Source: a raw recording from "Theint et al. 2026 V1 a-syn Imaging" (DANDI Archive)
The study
Lewy body dementias involve alpha-synuclein aggregates in cortical neurons and impaired visual perception. Thy1-jRGECO1a mice were injected in primary visual cortex (V1) with alpha-synuclein pre-formed fibrils, which seed aggregates, or a control solution, then imaged awake through a cranial window over the following months.

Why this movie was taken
It is one of many recordings, made to measure spontaneous and visually evoked activity. Here the head-fixed mouse faces a black screen, 5 months after injection; the file does not say which injection it got. The field is in upper layers of V1. jRGECO1a, a red calcium indicator, brightens in neurons and their processes when they fire; it does not report aggregates. Left: fluorescence. Right: the same field as dF/F over each pixel's 30th percentile in this clip, black 0% to white +60%; faint flickering grain is photon noise. The clip is a 59.6 s excerpt (150 frames, each averaging 4 raw frames taken at 10 Hz, so 0.4 s apart); brief events are blurred. Pixels are 1.1 µm. Frames were rigidly aligned; motion in depth and bleaching are uncorrected. Nobody chose the clip for its content, so it may be uneventful.

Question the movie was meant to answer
What spontaneous activity, if any, occurs in this field without visual stimulation, and where and when?

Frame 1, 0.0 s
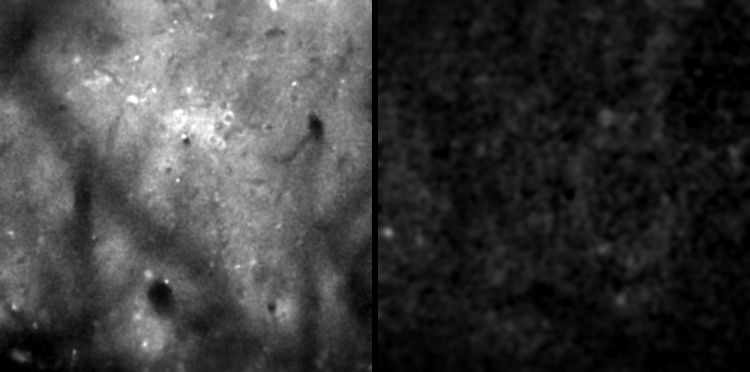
This is upper-layer V1 in an awake mouse, a dense mesh of dendrites and axons threaded by blood vessels. Thy1 drives jRGECO1a mainly in excitatory projection neurons, so the diffuse glow is mostly neuropil, probably including apical dendrites of deeper cells. A few neurons near the centre appear as small rings, as expected when the indicator fills cytoplasm but is largely kept out of the nucleus. Vessels carry no indicator, and their blood absorbs light, so they appear as dark bands and round or branching gaps. The compact bright puncta could be processes, indicator stored in lysosomes (known in these mice, PMC6181368) or autofluorescent lipofuscin; they cannot be read as alpha-synuclein aggregates.

When a neuron spikes, calcium enters through voltage-gated channels and jRGECO1a brightens. In Thy1-jRGECO1a V1 neurons the signal then halves in roughly 110 to 180 ms (PMC6181368), so a single short burst should be mostly gone within one or two of the 0.4 s samples. With a black screen, activity should come from recurrent cortical circuits, thalamic input and arousal or movement. Seeded alpha-synuclein could alter this by disturbing synapses or excitability, but this animal's injection is unknown.

At the start the network is quiet: dF/F lies near baseline almost everywhere, with only faint spots, one at the left edge and a few elsewhere, that barely exceed the noise. Bright resting fluorescence in the ringed cells is not matched by a strong calcium rise, so brightness alone does not mean firing.

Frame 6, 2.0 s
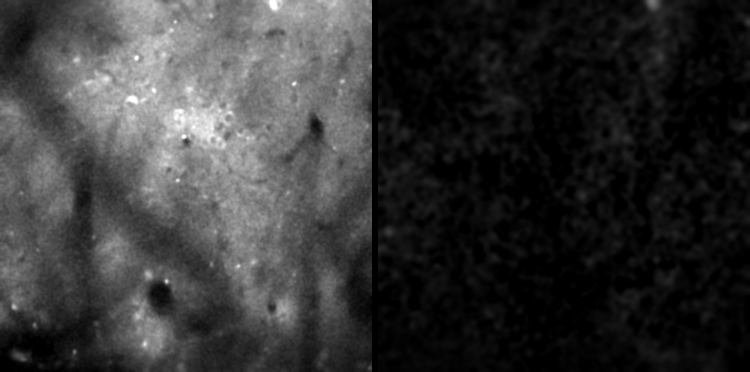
Individual structures fire briefly while the surrounding network stays near baseline. A compact bright structure up and to the left of the ringed cells gains fluorescence at 0.8 s, peaks at 1.2 s, nearly fades by 1.6 s and is gone by 2.0 s. That course fits a short burst of spikes followed by calcium clearance, though 0.4 s sampling hides the spike number. Because it responds, its brightness cannot be only lipofuscin or inert stored indicator; it is probably a small soma or a thick process.

A bright structure cut off by the top edge rises over the same period, stays high through 1.6 s and is dimming at 2.0 s. Its overlap with the first could reflect shared input or chance, and at the border tissue motion is harder to exclude. The left-edge spot seen at the start has faded.

The neuropil and ringed cells show no matching rise, so this is sparse local activity rather than a population event, and field-wide motion is unlikely to explain it.

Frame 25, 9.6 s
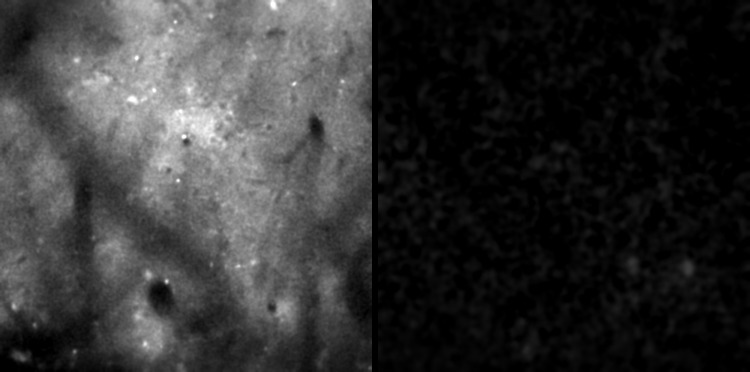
The network stays mostly quiet, as the local firing seen earlier ends and no population event replaces it. The structure at the top edge is back near baseline by 3.2 s, consistent with calcium being pumped out of the cytoplasm. The neuropil's dF/F is lowest near 4.0 to 4.4 s and slightly higher around 8.0 to 8.8 s, mainly in the lower right. That could be weak shared synaptic input, but so small a drift could equally come from motion in depth or a change in blood absorption.

Two small, separate spots are faintly raised in the lower right at 9.6 s, each by only about 10%. The one over a dim vessel shadow has been up since 8.8 s, longer than a single short burst would last; a small cell or process there may be firing repeatedly, although low resting fluorescence over the shadow makes its dF/F less reliable. The other, beside a short row of bright puncta, appears only at 9.6 s. I would call both possible events. Their overlap does not show that they are connected.

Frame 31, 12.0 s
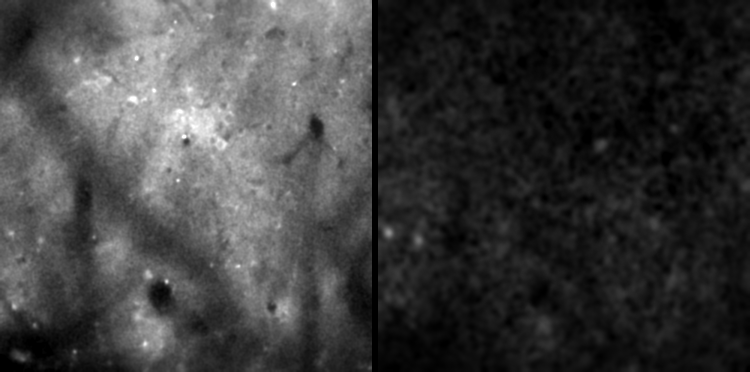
The network stays quiet until about 10.8 s, then begins a weak rise that is both local and diffuse. Near the left edge, one small structure brightens faintly at 11.2 s and reaches about 14% by 12.0 s; a neighbour closer to the edge starts at 11.6 s and overtakes it at about 19%. Both now stand out as puncta in raw fluorescence, consistent with calcium entering two processes or small cells, perhaps two parts of one neuron. A third, weaker rise lies at the right margin of the ringed-cell group, so one of those neurons may be starting to fire.

The neuropil also lifts at 11.6 to 12.0 s, by roughly 5% on average but unevenly: about 11% in the lower left, around the active pair, and only about 3% in the upper field, while the large lower vessel stays dark. Shared synaptic input, perhaps with a change in arousal, could do this. Motion in depth or changing blood absorption could also contribute, and the ringed cells' outlines do not become sharper to settle it. The two lower-right spots seen at 9.6 s have faded.

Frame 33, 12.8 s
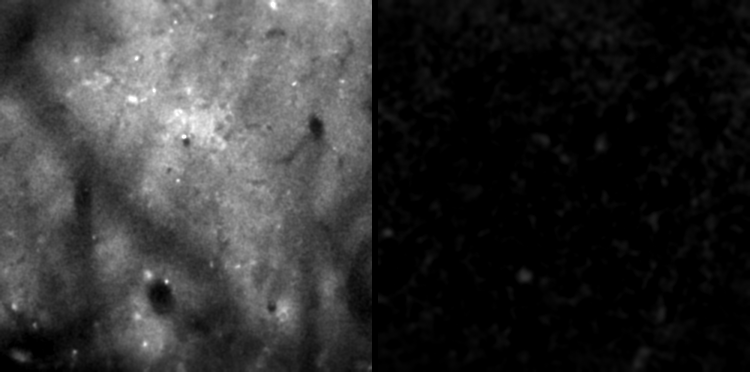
The weak diffuse rise at 12.0 s collapses within 0.8 s, and the frames do not settle whether neuropil calcium cleared or the tissue moved. dF/F drops across nearly the whole field, most completely through the centre and lower left, where the lift had been largest. The indicator's known half-decay of under 0.2 s allows calcium to clear this fast (PMC6181368), while small changes in the profiles of fine vessels mean some motion in depth cannot be excluded.

The two left-edge structures fade in order: the inner one is already dimmer at 12.4 s and lost by 12.8 s, while the outer one is still at its peak at 12.4 s and persists faintly. Calcium clearance could do this, but their puncta also nearly vanish from raw fluorescence, so loss of focus may contribute.

Against the falling background, two other structures brighten. A small one right of centre, level with the lower vessels' upper reaches, peaks at about 13% at 12.4 s and fades by 12.8 s. A bright structure beside the large lower vessel rises diffusely at 12.4 s and compactly at 12.8 s. Since the field dims as they rise, local firing is likely, though a position at a vessel edge keeps motion open for the second. The spot at the ringed cells' margin remains weak, without developing into a clear transient.

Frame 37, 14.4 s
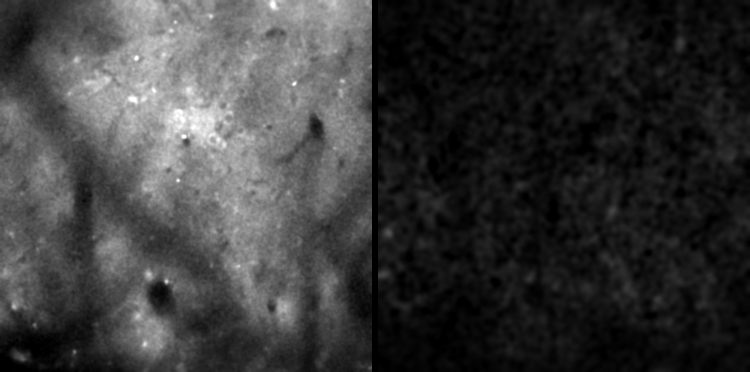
The structure beside the large lower vessel completes a brief local transient: it peaks at 13.2 s about 17% above its surroundings, is down to about 4% at 13.6 s and is indistinct by 14.4 s. A rise over about 0.8 s and a faster fall fit a few spikes followed by calcium clearance. Neighbouring structures on the same vessel edge do not brighten with it, which favours firing in a small cell or process, though its position still leaves motion possible.

The surrounding neuropil lifts slightly at 13.2 s, drops almost everywhere at 13.6 s, and rises again, first in the lower field at 14.0 s and then widely at 14.4 s. Such reversals could be brief shared input or brain movement in depth; with signals that decay within one sample, their speed alone does not decide it, and the ringed cells' outlines do not change in step. The outer left-edge structure rises again with the neuropil at 14.4 s. A spot beside the punctate row brightens for one frame at 14.0 s, too briefly to count as firing. No population event is evident.

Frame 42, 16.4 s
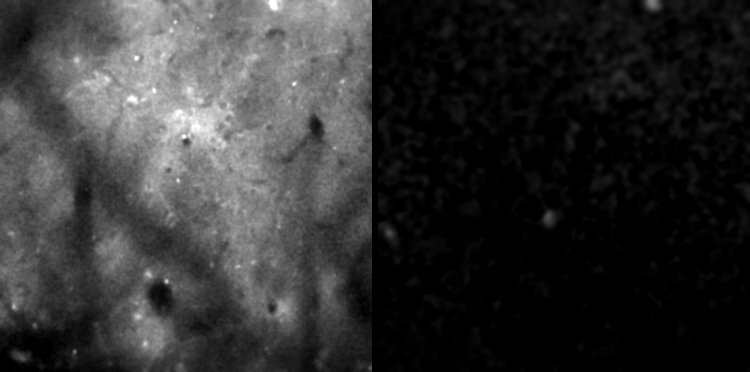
Sparse firing resumes while the surrounding neuropil falls back toward baseline. A small structure at the upper margin of the broad diagonal vessel shadow brightens at 16.0 s and holds about the same level, near 15%, at 16.4 s, when a small, possibly ring-like profile is visible there in raw fluorescence. It is therefore probably a small soma filling with calcium, though a focus shift could also reveal it. A very faint line leading up from it could be a dendrite, but is close to the noise.

The top-edge structure gives the stronger event: barely up at 15.6 s, it peaks near 38% at 16.0 s and is already declining, to about 23%, at 16.4 s. This second episode, as large as the first, suggests a recurrently active cell or process. The outer left-edge spot, weakly raised since 14.4 s, persists at 16.4 s.

The neuropil's lift peaks at 14.8 s, mostly in the lower right, then fades, especially below the centre. Motion in depth may contribute, but a general dimming cannot explain these local rises. Their overlap does not establish shared input, and the ringed cells show no clear transient.

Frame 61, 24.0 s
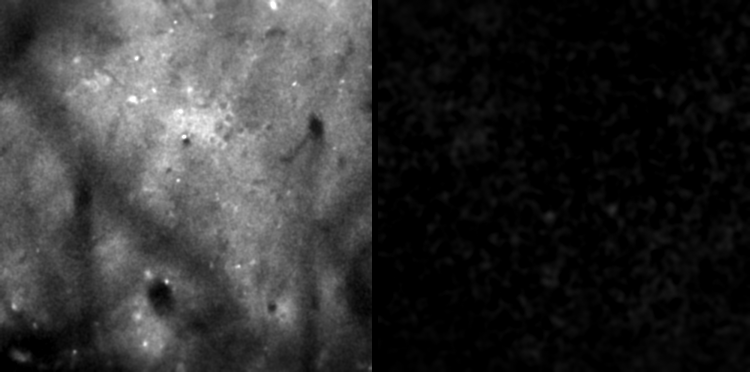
Individual neurons fire in turn, some in small groups, without recruiting the wider network. The small cell beside the diagonal vessel reaches its peak at 16.8 s, about 35% above its surroundings, and a thin process leading up from it lights up with it; this supports a soma with a dendrite. By 17.6 s it and the top-edge structure are back near baseline, while the structure on the large lower vessel's edge, active at 13.2 s, rises for a single sample.

At 18.4 s three separated structures rise together: one just below and to the side of that vessel, one right of centre and one at the bottom edge. The first is by far the strongest so far, peaking near 50% at 18.8 s, with thin processes extending from it, so it is probably a soma with neurites. It dips at 19.2 s and rises again at 19.6 s, which suggests two bursts, and leaves only a remnant at 20.0 s. The other two peak at 18.4 s and fade over the next second. Shared input could bring all three up at once; the field around them stays dark, so a general brightening cannot.

The small cell fires a second time, jumping to about 33% with its dendrite at 22.4 s, then declining slowly through 23.6 s, longer than a single short burst should leave. A weaker structure beside the vertical vessel is intermittently raised from 18.0 s. The ringed cells stay quiet.

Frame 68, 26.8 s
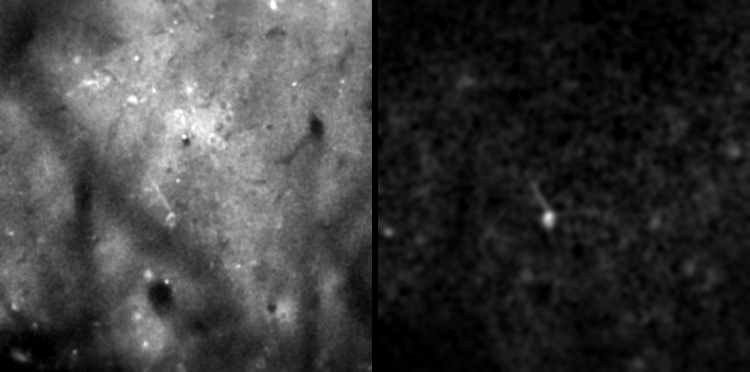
The small cell beside the diagonal vessel fires a third time, again together with its dendrite. Its soma begins to rise at 26.4 s and doubles to about 38% above its surroundings at 26.8 s, when the process leading up from it also stands out in dF/F. The same soma-and-dendrite shape at each strong episode makes its identification as a neuron firm. Calcium probably enters both compartments, as when spikes spread back into dendrites, but 0.4 s sampling cannot show where it began.

Other structures rise around it. The field is near baseline until an irregular bright structure up and to the left of the ringed cells and the inner left-edge spot brighten at 25.6 s; the outer left-edge spot follows at 26.0 s and stays up. At 26.4 s several faint spots appear at once, including the structure right of centre that was active at 18.4 s, while the surrounding neuropil is still near baseline. By 26.8 s most of these weaken and the neuropil itself has lifted by about 5%. This clustering could be loosely shared input, such as a brief arousal change, but motion could contribute to the diffuse part; the small cell's rise is the only strong event.

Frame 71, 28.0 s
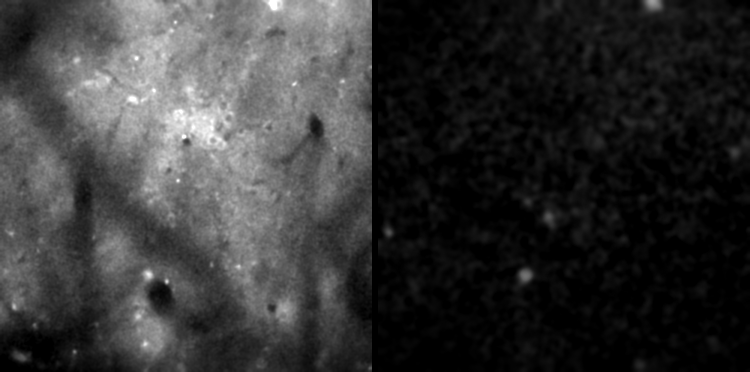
Three neurons or processes fire in overlapping succession, during a modest lift of the surrounding neuropil. As the small cell beside the diagonal vessel declines, the structure on the upper edge of the large lower vessel, active at 13.2 and 17.6 s, rises abruptly at 27.2 s, peaks at 27.6 s near 50% above its surroundings and is much dimmer by 28.0 s. At 27.2 s thin processes extend from it, one sideways and curving upward, another along the vessel's flank. It is therefore probably a soma with neurites filling with calcium, which makes vessel-edge motion a weaker explanation.

In the small cell, the dendrite dims by 27.2 s and is lost at 27.6 s, while the soma fades more slowly. Thin dendrites generally clear calcium faster because they have more membrane per volume, but the weaker dendritic signal also reaches the noise sooner. The top-edge structure begins a third episode at 27.6 s and peaks at 28.0 s. The neuropil is lifted by about 6% at 27.2 s and mostly settles by 28.0 s.

So many structures active within a second suggests loosely shared drive, though the number is only marginally more than independent firing would give by chance. The order does not show signals passing between them.

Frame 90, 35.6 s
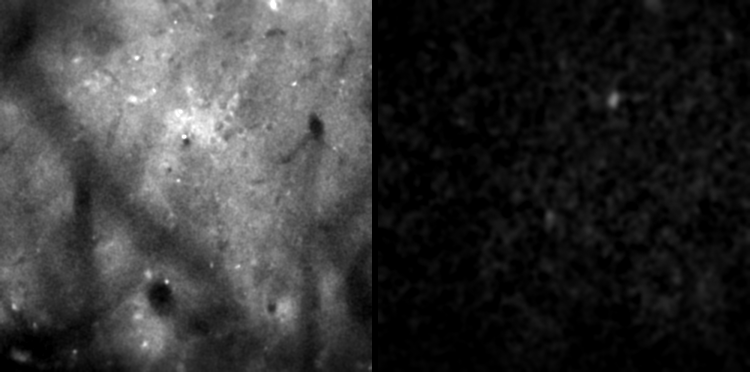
Single neurons keep firing, and nothing recruits the wider network. The small cell beside the diagonal vessel fires a second burst: having fallen to about 14% at 28.0 s, it climbs again at 28.4 s to about 34% at 28.8 s, then drops through 29.2 s. A structure beside the vertical vessel peaks in the same sample, at about 18%. The vessel-edge and top-edge structures have largely recovered by then, and the field is quiet by 29.6 s.

The vessel-edge soma fires again, starting at 31.2 s and peaking at 31.6 s, as strongly as at 27.6 s and visibly in raw fluorescence, with one of its neurites briefly visible; it is still bright at 32.0 s and nearly gone at 32.8 s. A small bump at 33.2 s may be a few further spikes. The rapid loss is as expected when calcium is cleared after a short burst.

The small cell rises weakly at 34.8 to 35.6 s. At 35.6 s a new compact structure brightens just above the right side of the ringed group, by about 22% over its surroundings, and a streak beside it stands out in raw fluorescence. The streak could be its process, or a slight focus shift could have revealed both. The top edge is only faintly raised.

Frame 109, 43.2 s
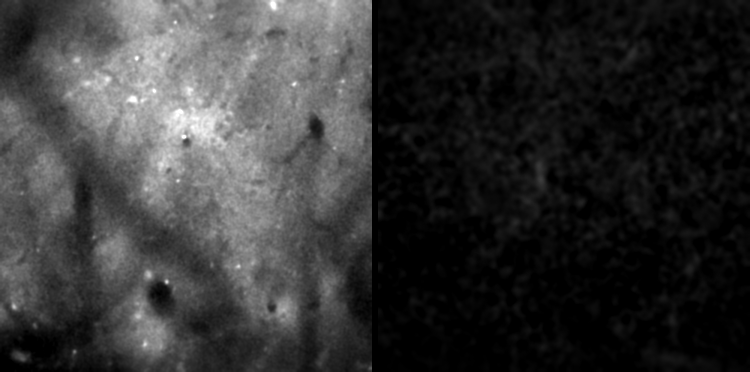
Sparse firing continues until about 41.2 s, with neurons or processes reaching modest calcium levels in turn, and then largely stops. At 36.4 s the structure right of centre, with short processes spreading from it, and the one at the bottom edge rise and fall together, as at 18.4 s, while the irregular structure up and to the left of the ringed cells also rises. The repeat of the same pair in a dark field favours shared input, or two parts of one active neuron, over chance or motion.

The top-edge structure has a fourth episode, jumping at 37.6 s to about 25% above its surroundings and fading by about 38.8 s. The small cell beside the diagonal vessel rises in the same sample and stays weakly raised until 38.8 s, without a clear dendritic signal; weak repeated firing would fit. The compact structure above the ringed group is at baseline at 36.8 to 38.0 s, then brightens in exactly the same place at 39.2 to 39.6 s while the neuropil is dim. That recurrence favours a repeatedly active small cell or process over the focus shift I raised at 35.6 s, though it does not exclude one.

A structure toward the right edge peaks at 40.4 s, at about 21%, and lasts to 41.2 s. By 42.0 s the field is quiet. The thin streak above the small cell at 43.2 s could be its dendrite, but the soma is silent and the signal is barely above noise.

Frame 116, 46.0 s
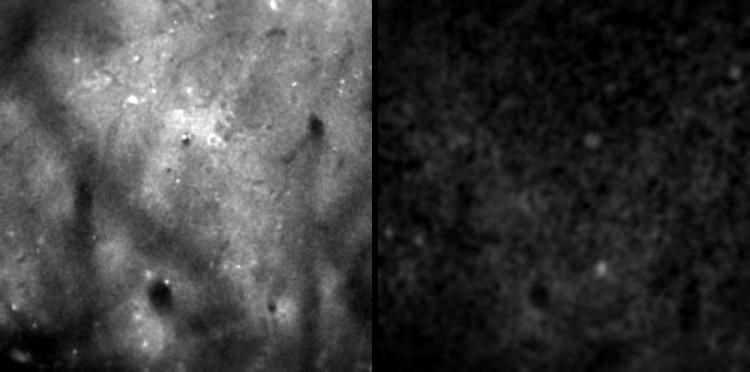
The same two structures fire together again, and then the network swings from unusually dim to slightly raised. At 43.6 s the structure right of centre, active at 18.4, 26.4 and 36.4 s, lights up as a small V, probably a soma or branch point with two fine processes; at 44.0 s only its compact centre remains. Its partner at the bottom edge rises with it, peaks at 44.0 s and persists through about 45.2 s, when nearly everything else is at or below baseline. Their repeated pairing in a dark field makes shared input, or a single neuron, more likely than chance.

Neuropil then recovers and is raised by about 6% by 46.0 s, most strongly along the diagonal vessel's shadow, about 11%, and only about 2% in the upper field, while the large lower vessel stays dark. A lift shaped like the vessel's shadow hints at changed shading by that vessel or motion, but neuropil calcium could add to it. A spot by the punctate row grows from 45.6 to 46.0 s, to about 18%, and a small right-edge profile and one ringed cell also brighten. That cell's ring stands out more clearly, so refocusing could explain it as well as firing. Faint left-edge spots reappear too, again with a neuropil lift; this repeated grouping makes my calcium interpretation there less secure, though shared arousal-related input remains possible.

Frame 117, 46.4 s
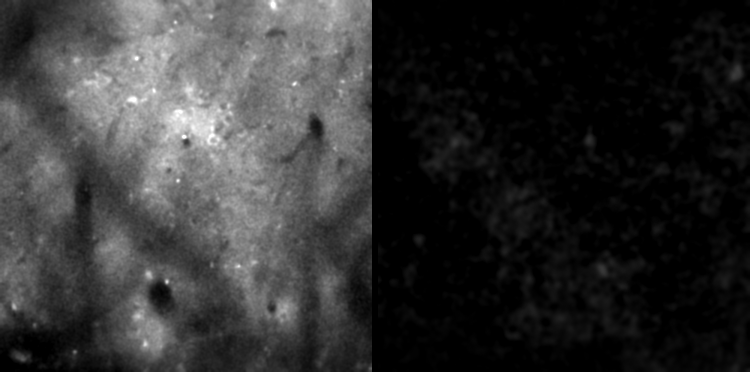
The network shows no new firing, and the lift at 46.0 s collapses within one 0.4 s sample. Average neuropil fluorescence falls from about 6% above its resting level to that level; only a band along the diagonal vessel's shadow, where the lift was largest, stays about 3% up. Neuropil calcium could clear this quickly, since this indicator halves its signal in under 0.2 s (PMC6181368), and tissue moving in depth could do the same. The fine vessel branch right of centre looks slightly more distinct, which allows some motion but is too small a change to explain the drop on its own. The lasting band along the vessel points to something tied to that vessel, perhaps its position or diameter.

The spot by the punctate row and the ringed cell dim with the neuropil, leaving weak remnants in place. Calcium clearance after a few spikes could do this, but their shared rise and fall keeps refocusing possible, especially for the ringed cell. The small right-edge profile persists while its surroundings darken, so it is the better candidate for local calcium entry, though still weak. Of the left-edge pair, only the inner spot remains faintly visible.

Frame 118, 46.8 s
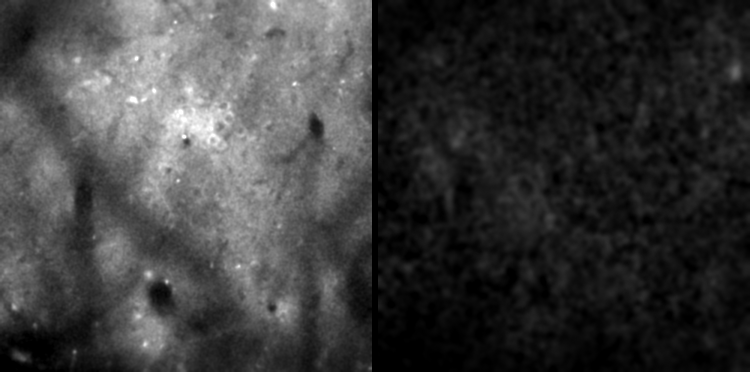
The network stays quiet, and the neuropil returns to about 5% above its resting level without any neuron joining in strongly. The lift reverses the drop of 0.4 s earlier and is again uneven: about 9% along the diagonal vessel's shadow and 4 to 6% elsewhere. A return this quick could be brief shared input or tissue moving back, and the fine vessel branch right of centre shows no matching change of focus; the strip along the vessel suggests that the vessel or its movement contributes. It is not a travelling wave that these samples can resolve.

The small right-edge profile remains raised, as it has through both the fall and the recovery of its surroundings. That independence modestly strengthens the case for calcium in a small cell or process, although it stays weak, at about 14% above its surroundings. The spot by the punctate row and the inner left-edge spot have now sunk into the background, and the ringed cell keeps only a trace, so none shows sustained firing. A faint streak on the flank of the vertical vessel is probably an edge shifting with the tissue.

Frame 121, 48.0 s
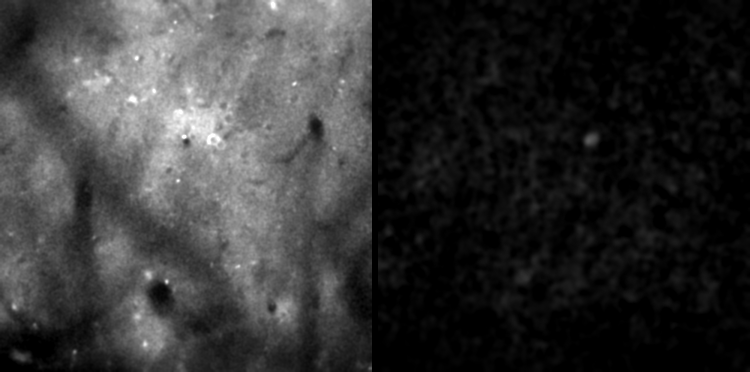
One of the ringed neurons gives the group's first clear transient, while the wider network falls back to baseline. Its dF/F rises within one sample at 47.6 s, to about 19% above its surroundings, and remains up at 48.0 s, when its ring stands out in raw fluorescence. Calcium entering the soma during a few spikes would fit, with the ring marking indicator in cytoplasm around a dim nucleus. The neighbouring rings and neuropil dim instead, which argues against a general brightening, though refocusing onto this soma could still enlarge the signal.

Just before, at 47.2 s, the repeatedly active small cell at the upper margin of the diagonal vessel brightens by about 20%. It is more than half faded by 47.6 s and lost by 48.0 s. At 47.6 s the compact structure above the ringed group, active at 35.6 and 39.2 s, rises weakly in the same place; one sample is little to go on, but the exact recurrence makes firing plausible. The right-edge profile persists to 47.2 s, then fades, consistent with a small calcium signal clearing or leaving focus.

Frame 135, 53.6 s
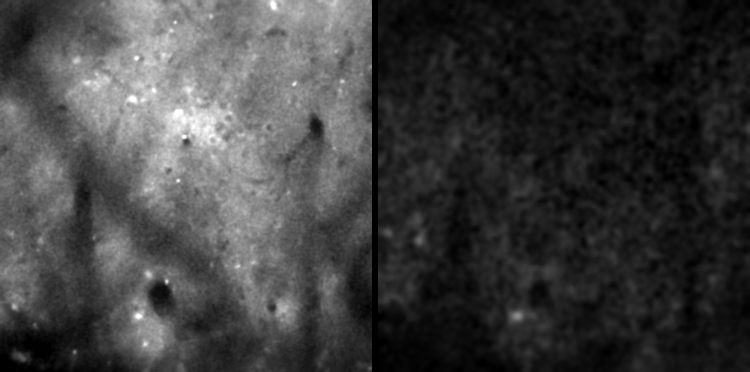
The ringed neuron brightens a second time, then a few other structures take over one after another. Its signal is gone at 48.8 s as the whole field dims, returns in the same place at 50.0 s, slightly larger than before, and is nearly lost by 50.8 s. Repeated firing fits, and the dark field around it favours that, but its ring also sharpens and fades in raw fluorescence, so refocusing may contribute.

At 50.4 s the structure right of centre and the one at the bottom edge rise together, stay high through 51.2 s and weaken together by 51.6 s. More than a second near peak suggests several spikes rather than one brief burst. The pair also rose together at 18.4, 36.4 and about 44 s, each time without a matching neuropil lift, so shared input, or two parts of one neuron, now fits better than a shared focal depth. The structure right of centre has a weak second rise at 52.8 to 53.2 s.

The structure below the large lower vessel, strongly active at 18.8 s, starts to rise in a dark field at 52.8 s, peaks at 53.2 s near 30% and is already declining at 53.6 s, a renewed burst. The neuropil and left-edge spots also lift at 53.2 to 53.6 s, most along the diagonal vessel's shadow and in the lower left.

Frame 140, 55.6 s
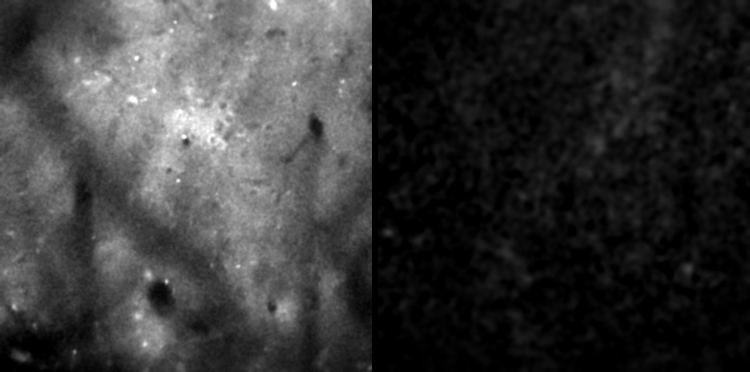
The network comes closest to a shared event, and then falls quiet. At 54.0 s neuropil is lifted by nearly 9% on average, most in the lower left and along the diagonal vessel's shadow, and about ten small structures stand out above it at once, against one or none in most samples. Loosely shared input, perhaps with arousal, would fit. So would brain movement, because the left-edge pair, which tends to follow the neuropil, is among them; so I would not call this a population event.

Within it, the structure below the large lower vessel declines as the soma on that vessel's upper edge brightens. That soma peaks at 54.4 s, dips at 54.8 s, rises again at 55.2 s and is nearly lost by 55.6 s. Two short bursts would fit, although a focus shift could produce the dip.

The neuropil falls to about 3% at 54.4 s, recovers to 6 or 7% at 54.8 to 55.2 s, now including the upper field, and then settles. The left-edge pair stays bright through the first fall; the inner spot fades slowly from 54.0 s while the outer one grows to 54.8 s and then declines. That brief independence, and the same fading order as at 12 s, supports some calcium entry there. A spot beside the punctate row also outlasts the first fall, while weaker rises right of centre and toward the right edge fade with it.

